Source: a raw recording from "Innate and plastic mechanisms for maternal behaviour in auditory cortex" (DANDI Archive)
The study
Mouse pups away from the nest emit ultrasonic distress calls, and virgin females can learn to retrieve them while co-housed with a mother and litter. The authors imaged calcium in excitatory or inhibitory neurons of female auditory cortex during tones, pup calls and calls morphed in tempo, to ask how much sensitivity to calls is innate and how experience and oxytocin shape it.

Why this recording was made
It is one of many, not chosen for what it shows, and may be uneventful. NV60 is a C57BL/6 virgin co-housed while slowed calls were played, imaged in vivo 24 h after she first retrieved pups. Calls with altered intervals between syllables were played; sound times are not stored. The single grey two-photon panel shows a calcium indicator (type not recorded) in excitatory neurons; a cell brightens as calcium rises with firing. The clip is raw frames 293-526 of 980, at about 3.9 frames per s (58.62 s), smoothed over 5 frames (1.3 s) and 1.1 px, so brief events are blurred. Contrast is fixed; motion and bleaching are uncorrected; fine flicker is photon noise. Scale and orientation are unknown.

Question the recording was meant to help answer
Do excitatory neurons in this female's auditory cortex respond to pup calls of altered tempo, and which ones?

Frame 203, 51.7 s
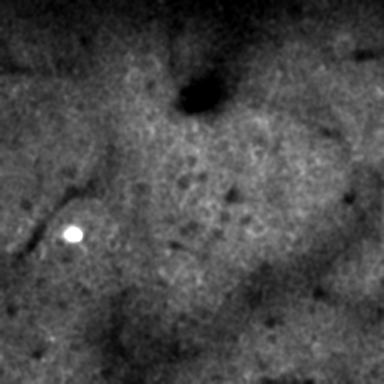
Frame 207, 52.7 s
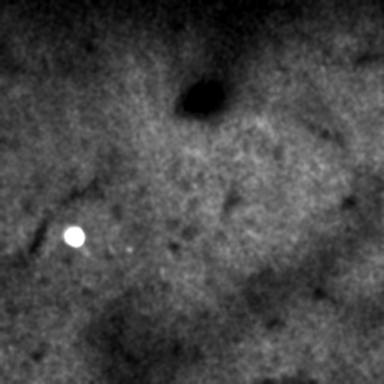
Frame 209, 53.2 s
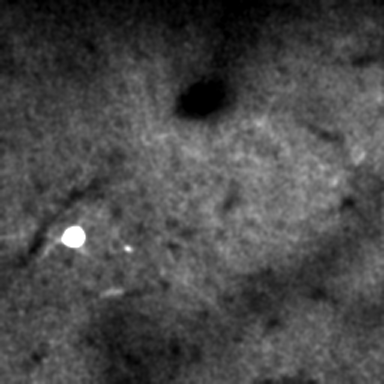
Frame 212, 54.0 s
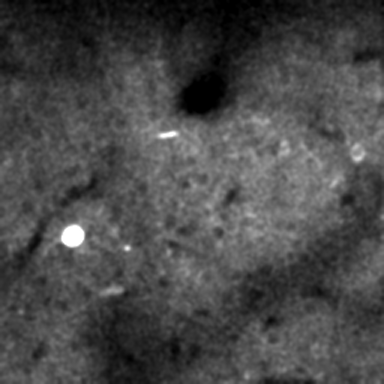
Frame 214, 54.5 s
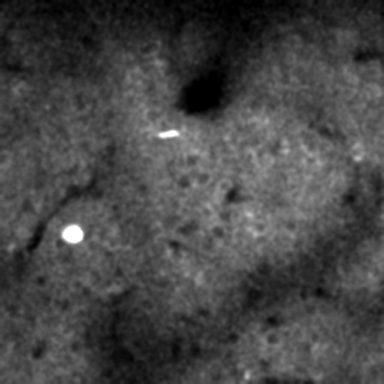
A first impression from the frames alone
The largest calcium rise begins about a second before the largest brain movement. Seen: the saturated area expands from about 50.9 s while vessels and nuclei are steady, and fine outlines begin to blur only at about 52.2 s. Several processes light up during or after the movement. Inference: the neuron may be driven by an arousal change or preparatory signal that precedes a body movement, or a sound may drive the cell first and a startle or movement later. It is a single event, and the 5-frame smoothing makes a large signal appear early, so the lead needs raw data.

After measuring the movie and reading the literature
One neuron brightens before a large brain shift
One auditory-cortex neuron brightened about 0.8 to 1.3 seconds before a large sideways brain shift (1 of 15 usable shifts), but a faint loss of image sharpness began in the same frame and the other 14 shifts had no clear early brightening, so nothing shows that the cell predicts movement.

What could not be tested comes first. Sound times, body video and raw frames are missing, so the cause of this event is untested. And one measurement went against the reported order: a faint loss of sharpness starts in the same raw frame as the cell's rise (5-frame mean z about 2 against a quiet maximum of 1.1), and a small vertical excursion of about 2.8 SD occurs at raw 205. The tissue was therefore not demonstrably still.

What is seen is narrower. A compact excitatory neuron in auditory cortex rises by 14 and 24 SD at raw frames 202 and 203, with its dendrites. The large lateral shift begins at raw 207, or at 205 if that excursion is counted, so the lead is 0.8-1.3 s. The five-frame mean could have made both signals appear early but by the same amount; differences that undo it, and pixels that never saturate, retain the order. The excerpt is 234 of 980 raw frames, chosen without reference to this event as far as the record says, and a single plane cannot exclude axial motion. The cell's larger second pulse falls during the shift, where focus may contribute.

The whole field brightens by about 10% in the cell's first frame. Four other large field steps come with little or no rise of this cell, so field and cell are not tightly bound.

Does the cell predict movement? The same field and cell were recorded in two more clips of this mouse. Of 15 usable shifts over 0.35 px, 1 had a clear preceding rise. Across the other 14 the mean lead matches random times (p = 0.31), as does the background (p = 0.55). One lead, 0.042, sits at its chance limit of 0.043. The cell tends to be higher during shifts (p = 0.067), which neither establishes nor excludes weak movement coupling or focus change. In rec_15981151 it rises strongly at frame 221 with no shift in the remaining 2.3 s. Only one other shift, 1.8 px, approaches the reported 2.7 px, so a rule for very large movements is barely tested.

I favour a sparse transient beside a movement, by coincidence or shared cause, at about 70%; movement that begins with the cell is the main rival. The nearest opened paper reports movement-modulated excitatory neurons in this area in 399 of 6,359 cells, with tracked movements and sound times. Nothing general is new here. The source paper could not be opened. This concerns one cell in one mouse. Timing partly confirmed; preparatory reading not supported.

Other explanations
1) Movement starts with or before the cell and large lateral shift is its late phase (about 17%). For: faint blur from raw 202, dy excursion at 205, cell tends to be higher during shifts. Against: blur is small and no lateral shift over about 0.3 px to raw 204; other shifts evoke little.
2) Arousal or preparatory signal before movement (about 8%). For: field step with the cell. Against: no neuropil lead over 14 other shifts (p = 0.55) nor cell lead (p = 0.31).
3) Focus change makes the first rise (about 4%). For: faint blur in the same frames. Against: 14-24 SD rise with dendrites, and far stronger blur (z 17-26) at raw 207-209 follows a period in which the cell is declining. For the SECOND pulse focus is not excluded; the spot 52 px right, 13 px below lights with the cell in 1 of 2 other clips without a shift (z 10.6, rec_15981151) and not above criterion in rec_15981153 (z 5.2).
4) Smoothing or saturation (about 1%): see full report.
Within the main explanation, sound cannot be told from coincidence. Against a sound-triggered movement: published whisking latency 67-100 ms, though slower sound-evoked movements exist.

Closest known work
Nearest: PMC13326863 (opened). Excitatory layer 2/3 auditory cortex neurons, two-photon, with whisker and body tracking; 399 of 6,359 cells (6.3%) modulated by spontaneous whisking, and sound-triggered movement treated separately. Same: cell class, area, movement-linked activity and the sound-versus-spontaneous problem. Differs: thousands of events and known sound times. Left as new here: nothing general, only the timing of one event in one cell.
PMC10499203 (opened, passages): neurons of this area encode locomotion speed; no pre-movement event in the passages read.
PMC9905016 (opened, passages): sounds evoke movements; in visual cortex movement precedes activity by tens of ms.
PMC5883328 (opened): no match for the words searched.
PMC8387235 (opened, passages): maternal study, no such result in those passages.
PMC7318612 (abstract only): z-motion artefacts in behaving mice.
PMC4248668 (not openable): recalled lead on corollary discharge, not a test.

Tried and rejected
Smoothing as source of the lead. Method blind to lateral motion: injected shifts recovered. First sharpness test used a reference overlapping the baseline and gave z about 3; repeated with separate references and injected blur, the effect shrank but stayed. My earlier claims 'at least 1.0 s', 'first pulse nearly over' and '16 shifts tested' were too strong and are corrected. Cell-motion correlation: 0.62 in the main clip, 0.18 and -0.04 in the others. Background autocorrelation gave no usable sound times. Movies of three other mice measured but hold no test of this cell.

